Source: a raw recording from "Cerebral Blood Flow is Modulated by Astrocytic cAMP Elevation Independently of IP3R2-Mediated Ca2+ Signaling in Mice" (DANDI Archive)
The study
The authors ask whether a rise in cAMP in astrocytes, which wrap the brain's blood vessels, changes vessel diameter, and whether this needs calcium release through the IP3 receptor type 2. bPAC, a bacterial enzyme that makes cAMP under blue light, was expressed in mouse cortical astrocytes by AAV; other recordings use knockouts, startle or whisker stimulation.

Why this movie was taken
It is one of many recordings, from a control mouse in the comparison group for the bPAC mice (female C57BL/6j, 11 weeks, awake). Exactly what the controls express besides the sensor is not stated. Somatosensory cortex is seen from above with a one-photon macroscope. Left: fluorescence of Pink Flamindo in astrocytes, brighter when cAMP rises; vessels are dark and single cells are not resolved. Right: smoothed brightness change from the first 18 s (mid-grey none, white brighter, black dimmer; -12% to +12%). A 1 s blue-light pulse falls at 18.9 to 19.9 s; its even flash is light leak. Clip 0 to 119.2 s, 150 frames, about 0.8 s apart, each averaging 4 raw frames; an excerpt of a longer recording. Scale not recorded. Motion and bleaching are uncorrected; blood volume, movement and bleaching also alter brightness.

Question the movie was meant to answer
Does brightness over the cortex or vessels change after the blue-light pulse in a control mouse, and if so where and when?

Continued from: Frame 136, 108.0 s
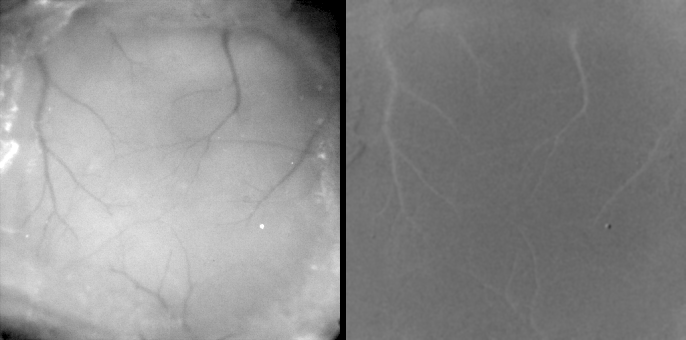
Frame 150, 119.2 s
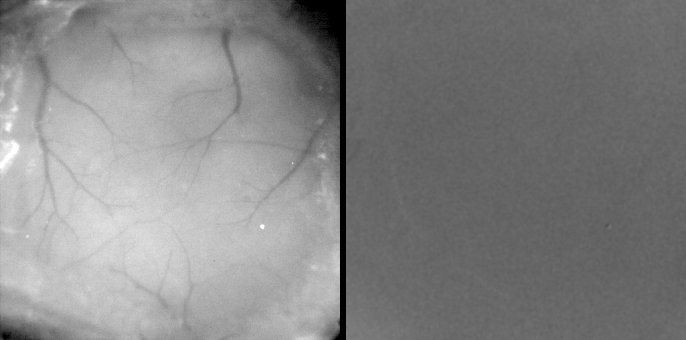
The pial vessels return to their earlier state over about 6 s, and a transient fall in blood volume accompanied by brain movement explains their brightening best. At 109.6 s the side trunk's lower part and the lower vessels carry paired bright and dark edges, as the displacement peaks at 5-6% of the side trunk's width. By 112.0 s the brain has moved back to its original position, yet the vessel lines stay as strong through 112.8 s, so sideways movement did not create them. The lines and the glow at the upper margins fade together by 114.4 s, when the side trunk is slightly darker than tissue, perhaps as it refills. The tissue follows with a partial, uneven recovery from about 3% to 2% below baseline by 113.6 s, which supports some loss of blood from smaller vessels too.

The cortex ends evenly dim, about 2.5% below baseline, with vessels and tissue nearly matched apart from a faint line on the lower side trunk. Bleaching or illumination drift fits this uniform loss; small-vessel filling or a modest astrocyte cAMP fall remains possible.

Across the 99 s after the pulse, this control cortex shows no sustained Pink Flamindo rise. Trunk widths end within about 1% of their pre-pulse values, and the fluctuations resemble those before the light; small responses could be missed.

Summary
Astrocytes fill this cortex, and their endfeet wrap its vessels. Their Pink Flamindo signal would brighten with cAMP, while blood absorbs light and keeps the pial vessels dark. Before the pulse the tissue wandered by about a percent, and the pial network brightened briefly from 3.2 to 6.4 s and darkened at 18.4 s. The blue light raised brightness by more than 12% over most of the window at 19.2 s. A residue of 2-6% remained at 20.0 s and had almost gone by 20.8 s, too fast for likely cAMP clearance.

The tissue then dipped to about 1% below baseline, and the whole pial network brightened at 26.4-29.6 s while the tissue briefly returned to baseline. The tissue fell to about 2% below by 51-55 s, interrupted at 47.2 s, and rebounded at 56.0 s. Irregular swings of vessels and tissue, 5-8 s apart, followed to 88.8 s. The brain shifted slightly sideways at 84-86 s and moved back by 112 s. The tissue was nearly 3% below baseline by 99.2 s, the vessels brightened together from 107.2 to 112.8 s, and the cortex ended evenly dim, about 2.5% below baseline. Blood-volume fluctuation, brain movement and bleaching probably all contributed.

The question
The movie answers this partly. Brightness changes after the pulse, but no change can be assigned to the light beyond the leak, at 19.2 s and, as its probable tail, 20.0 s. From 20.8 to 36.0 s the tissue varies between about 1.2% below and 0.2% above baseline, with no sustained rise. For comparison, a bPAC mouse given the same pulse stayed about 10-15% above baseline for half a minute. The vessel brightening about 7 s after the pulse resembles the one at 3.2 s, before the light. A second awake recording of this mouse also brightened along its vessels, peaking about 6 s after its pulse, but again at 80-92 s, so arousal by the flash is possible and chance timing is not excluded. The later dimming is even across the tissue and has no clear onset at the pulse. Apart from single-frame noise and brief narrowing during the bright episodes, trunk widths stay within about 2-3% of their pre-pulse values. The leak hides the first second, and one trial cannot exclude a small response.

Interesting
1. Large vessels often changed before the tissue, darkening first at 73.6 and 79.2 s and brightening first at 46.4, 76.8 and 107.2 s; overall the tissue follows by up to one frame. Blood may fill and leave pial vessels ahead of smaller ones, as in vasomotion, which is episodic at 0.05-0.25 Hz in awake mice [PMC12361817]. Confidence is low to moderate, because the order failed at 84.0 s and sampling is coarse. Faster imaging at a haemoglobin-isosbestic wavelength, with lag analysis, would test it.

2. The pial network brightened together at 3.2-6.4, 26.4-29.6, 56-60, 64-66.4, 84.8-87.2 and 107.2-112.8 s, more weakly at 46.4 s. I am confident the strong episodes recur. Larger trunks' shadows weaken by about 10% without widening, which favours less blood over defocus; locomotion lowers haemoglobin early in draining veins of other awake mice [PMC11931294]. Several, but not all, come with a small brain shift, so body movement may drive both. Pupil and locomotion tracking, with two-photon diameter measurements, would test this.

3. The tissue stayed about 2-3% below baseline from 99.2 s, with only a partial rebound of about 1% after 107.2 s. Bleaching, small-vessel filling or lower astrocyte cAMP could cause this; confidence in a cAMP fall is very low. A cAMP-insensitive sensor mutant and no-pulse recordings would test it.

